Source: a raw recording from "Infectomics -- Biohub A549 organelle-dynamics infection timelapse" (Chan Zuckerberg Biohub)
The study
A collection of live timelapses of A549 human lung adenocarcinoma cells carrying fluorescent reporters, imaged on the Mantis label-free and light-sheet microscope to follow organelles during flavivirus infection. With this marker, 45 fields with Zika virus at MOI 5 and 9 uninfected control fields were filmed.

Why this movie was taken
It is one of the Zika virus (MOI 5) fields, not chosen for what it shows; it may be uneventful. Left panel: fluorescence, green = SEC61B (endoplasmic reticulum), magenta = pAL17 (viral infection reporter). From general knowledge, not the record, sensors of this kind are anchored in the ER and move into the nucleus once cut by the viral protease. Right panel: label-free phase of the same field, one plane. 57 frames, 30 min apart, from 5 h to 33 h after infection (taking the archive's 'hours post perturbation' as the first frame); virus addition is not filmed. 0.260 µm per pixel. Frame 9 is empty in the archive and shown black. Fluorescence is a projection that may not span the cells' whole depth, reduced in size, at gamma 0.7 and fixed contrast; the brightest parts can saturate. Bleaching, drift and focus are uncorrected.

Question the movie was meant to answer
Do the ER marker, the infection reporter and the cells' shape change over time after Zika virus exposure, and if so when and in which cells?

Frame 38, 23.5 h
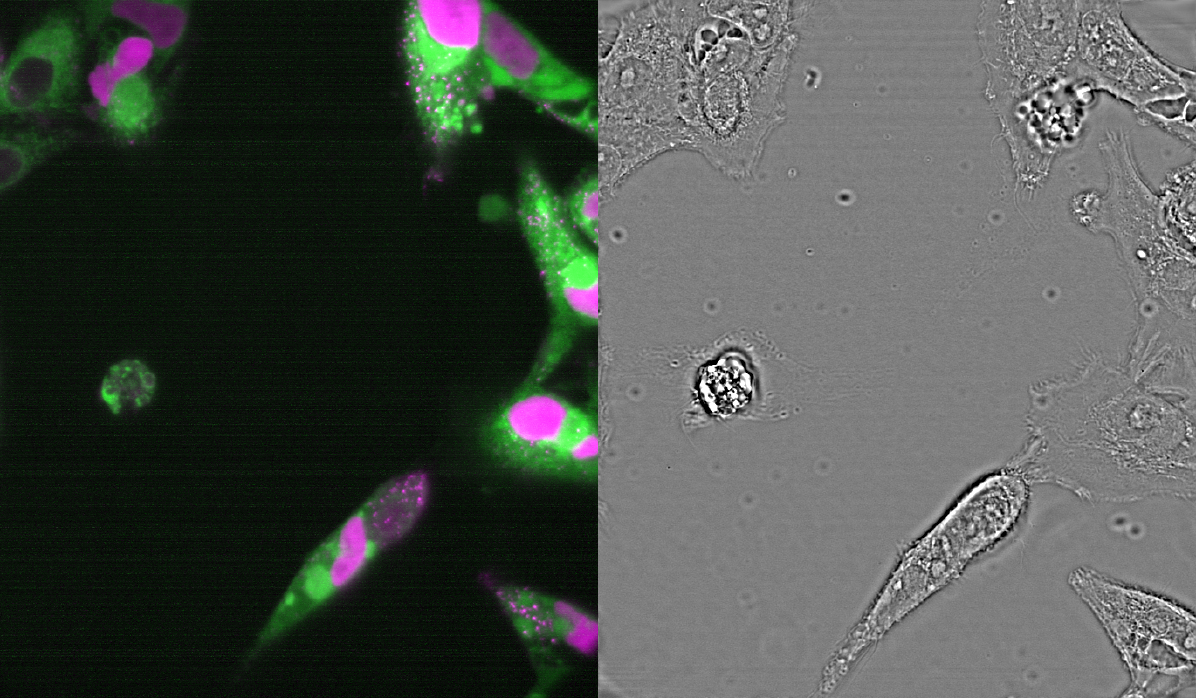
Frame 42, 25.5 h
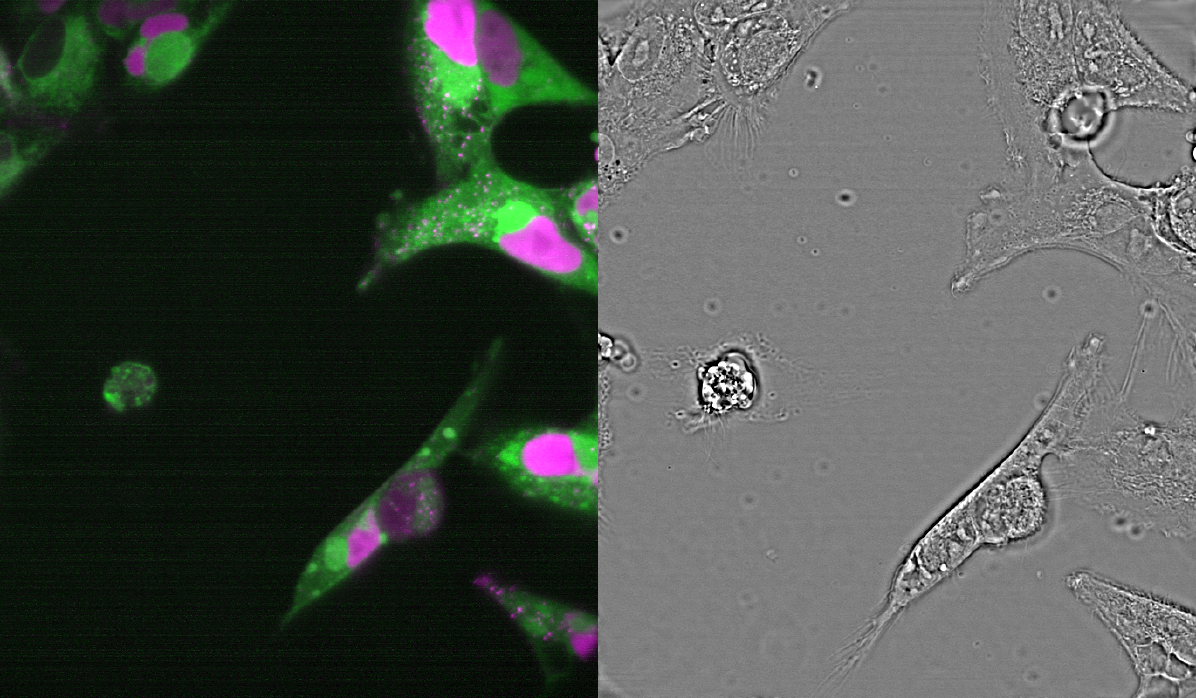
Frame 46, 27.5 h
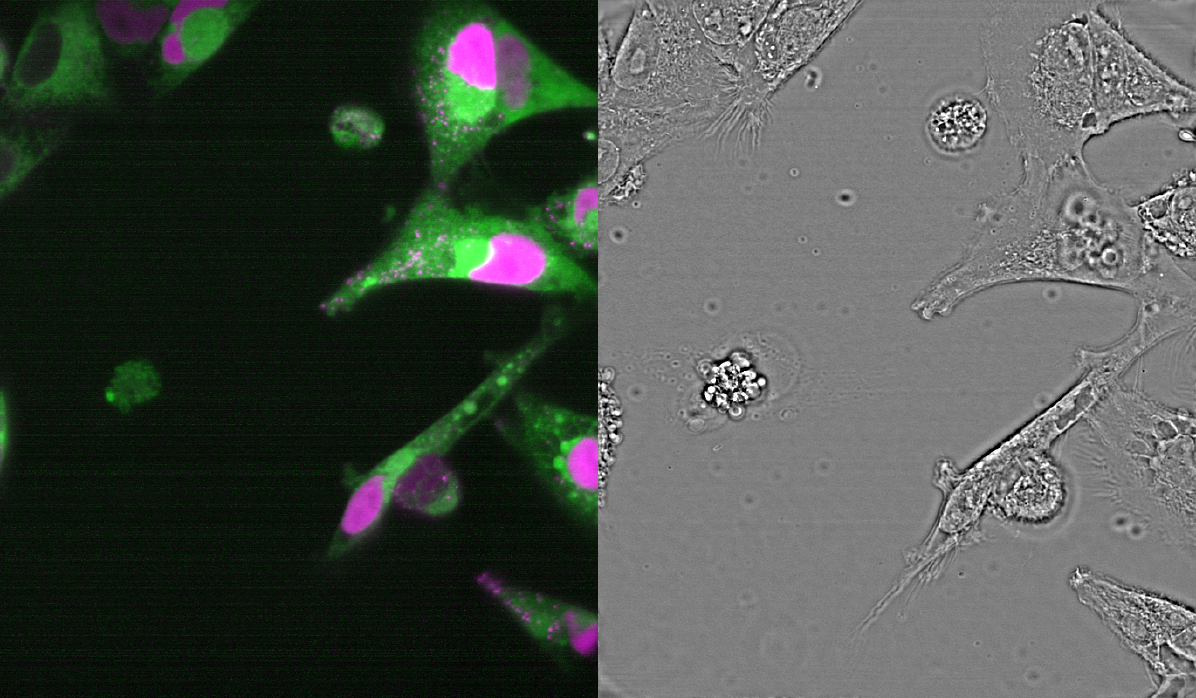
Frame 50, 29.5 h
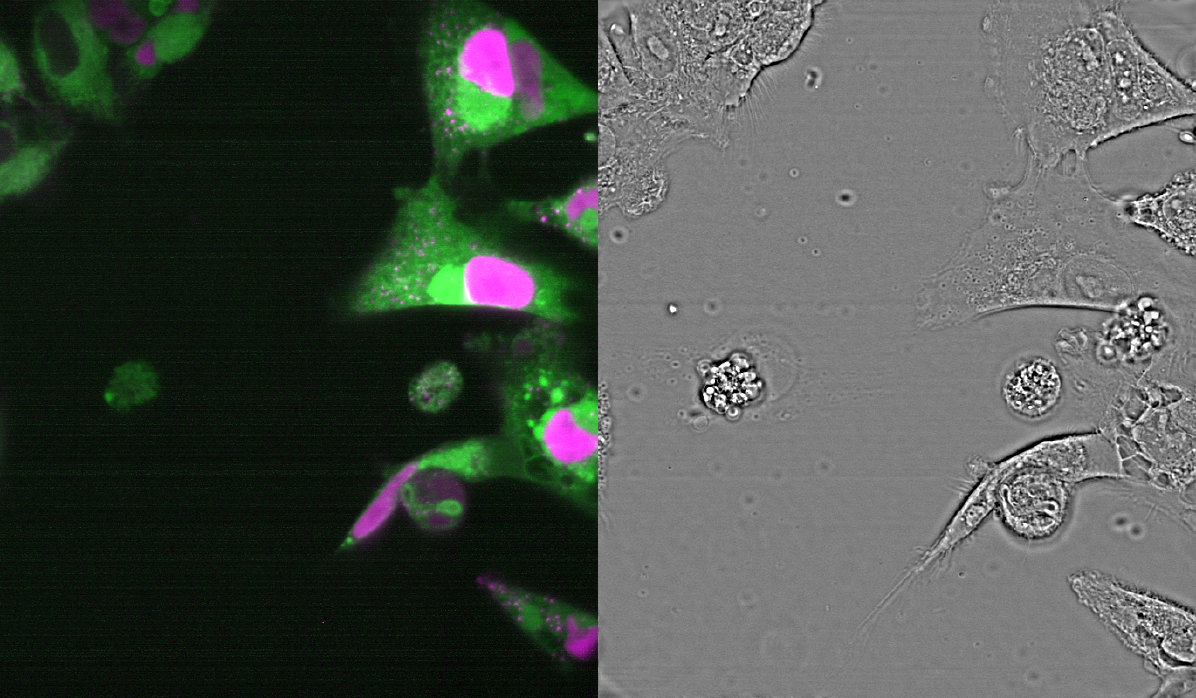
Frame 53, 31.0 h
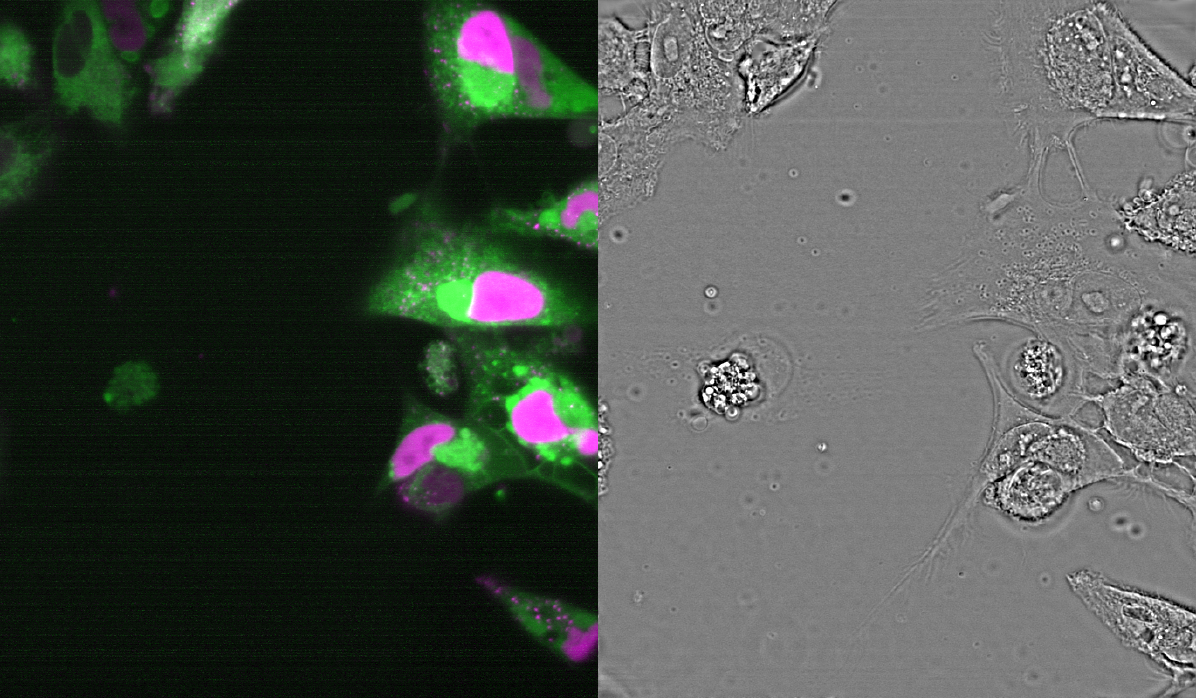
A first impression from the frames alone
The dense ER mass follows the cell's polarity axis and moves round the nucleus when the cell turns. Frames: in the right-edge cell the compact SEC61B mass lies on the side of the nucleus facing the upper process at 22.5-23.5 h. It faces the new process at 24-25.5 h and the broad fan at 26.5-33 h. In the spindle cell the SEC61B globule sits behind the nucleus until 25.5 h. By about 26 h dense ER lies on the opposite side, toward the new process, where the later front also forms. Knowledge: the centrosome and Golgi often reorient relative to the nucleus when cells change direction, and flavivirus replication centres collect near the nucleus. Inference: the mass may be tied to the centrosome or Golgi, or the nucleus may rotate around a fixed mass. A replication-like compartment would then be carried as part of the cell's polarity system rather than staying in place. Two cells is a small sample, and for the spindle cell the globule may have dispersed and a new mass formed instead of one mass moving.

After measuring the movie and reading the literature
Infected cells' dense ER weakly faces forward
In Zika-infected lung cells the compact clump of endoplasmic reticulum beside the nucleus lay on the leading side on average in 62 of 94 moving cells, and in one cell it slid past the nucleus to a new front, but in 20 of 24 cells that reversed direction it stayed roughly where it was.

What speaks against the claim comes first. If the dense ER mass followed polarity, it should change sides when a cell reverses. Of 24 cells that turned by more than 90 degrees over 3 h windows, 20 changed the mass direction by under 60 degrees and only 2 by more than 90. The main movie shows no forward bias (3 of 8 cells). No uninfected control for the angle could be measured, because nuclei segment badly there, and neither centrosome, Golgi nor virus is marked.

What is seen: Zika-infected A549 cells gather ER into a compact body against the nucleus in all four other infected movies, and not in the uninfected one. In the spindle cell the described event is real. A process grows out opposite the globule by 25 h. Between 25.5 and 27.5 h the globule slides along the flank of the nucleus, or over it, since this is a projection, and ends about 155 degrees away, having travelled 27 um against 9 um for the nucleus. It merges with a smaller patch already there. The nucleus advances only afterwards. The tail thins and the attached neighbour rounds up at the same time, so passive sweeping is possible. In the right-edge cell the mass faces the process and then the fan, but at frames 42-45 nucleus and mass turn largely together, and before frame 42 the nucleus is cut by the image edge.

Across the five infected movies the mass lay forward on average in 62 of 94 moving cells (p = 0.003; mean cosine 0.24 [0.12, 0.36]). Motion borrowed from other cells of the same field and time abolishes this, so drift is not the cause. The mass predicts motion even when it and the rest of the cytoplasm disagree. The bias is small, is near zero for lower-contrast masses, and about 9 of 40 detections checked by eye were off the mass or in a neighbour. The lag test cannot say which leads.

The cause is untested. The nearest paper opened places Zika replication vesicles and modified ER at the microtubule-organising centre of A549 cells, and normal migrating cells already bias ER forward, so an ordinary weak coupling would suffice. Another paper finds compartment movement independent of microtubules. A relation to migration has been suggested for Zika, and a commentary describes nuclear rotation for cytomegalovirus. What is left as new is the weak forward bias in these 94 infected cells and one overtaking event, with no evidence that either is specific to the virus.

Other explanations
1) Passive sweeping by cytoplasm and shape change (about 30%; may be the cause in the spindle cell): its tail thins while cytoplasm enters the new process, and the neighbour rounds up beside the nucleus at frames 42-43. Mass follows the process rather than leading it. Against: cytoplasm geometry predicts motion less well, but Voronoi cell territories are crude.
2) Whole-unit rotation: fits most of the right-edge turn at frames 42-45; fails for the spindle cell.
3) Dissolution and re-formation: mostly excluded in the spindle cell by the flank position and similar area; merging occurred.
4) Measurement artefact for the population result (about 20%): of 40 random detections that I judged by eye, about 31 sit on a mass beside the right nucleus, about 4 on a neighbouring cell and about 5 on diffuse or off-centre ER. Random errors would weaken the bias, but picking a neighbour need not be random. The detector also fires on uninfected cells (167 of 195 objects). Many turns may be nuclear jitter, which would make the turning test too pessimistic.
5) Random orientation: disfavoured for pooled data, not for the main movie alone.
6) Projection and averaging: a 2D projection can show a mass above or below the nucleus as beside it, so the spindle passage may run over the nucleus, and angles are less certain when the offset is short. Gamma and saturation affect areas more than directions. Pooling cells by movie can hide that the bias is carried by some fields.

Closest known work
Nearest: PMC13288479 (opened, passages): in A549, Zika replication vesicles and modified ER cluster on one side of the nucleus at the MTOC in a vimentin cage, aggresome-like. Same cells and virus. Left as new: only the angle of such a mass to motion, and the one overtaking event.
PMC8699624 (opened, passages): Zika viroplasm with centrosome and Golgi MTOC at its core in SNB19 cells; speculates that the Golgi MTOC may affect polarized migration and cites cytomegalovirus nuclear rotation. No viroplasm angle against migration in the passages read.
PMC10754076 (opened, passages): live imaging of Zika ER clusters growing, merging and moving to perinuclear main compartments of 50-300 um2, independent of microtubules and actin. Matches sizes and merging; cuts against simple MTOC dragging.
PMC10766649 (opened, passages): SUN2 needed for perinuclear SEC61B/NS1 gathering in Zika infection; a possible nuclear tether.
PMC8546703 (opened, passages): commentary on Procter 2018/2020, cytomegalovirus assembly compartment as a Golgi-derived MTOC controlling nuclear rotation; closest in kind, different virus; primary papers not opened.
PMC7195445 (opened, passages): ER is frontally biased in ordinary migrating cells, so a forward ER bias needs no virus.
PMC7593626, PMC12058119, PMC5021942 (abstracts only): centrosome/Golgi reorientation to the front in migration.

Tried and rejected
First two automated trackings of the right-edge cell locked onto the neighbouring lower cell; redone with a spatial limit and overlays in a check. Cell-body axis in isolated cells (cos 0.94, 6 cells) rejected as evidence: the elongated body forces it. Lag test: flat, 0.15-0.31 from -8 to +8 frames, so it cannot say whether mass leads or follows. Low-contrast patches as an internal control: only 4 and 11 frames below contrast 1.6, too few; contrast also depends on cell thinness and background in the ring. Mass sweeps >90 deg in 18 of 71 long tracks not used, because segmentation jumps were not checked track by track. Uninfected cells failed as a quantitative control. A check stopped on a script error after the sign test; the rest was rerun in a check.

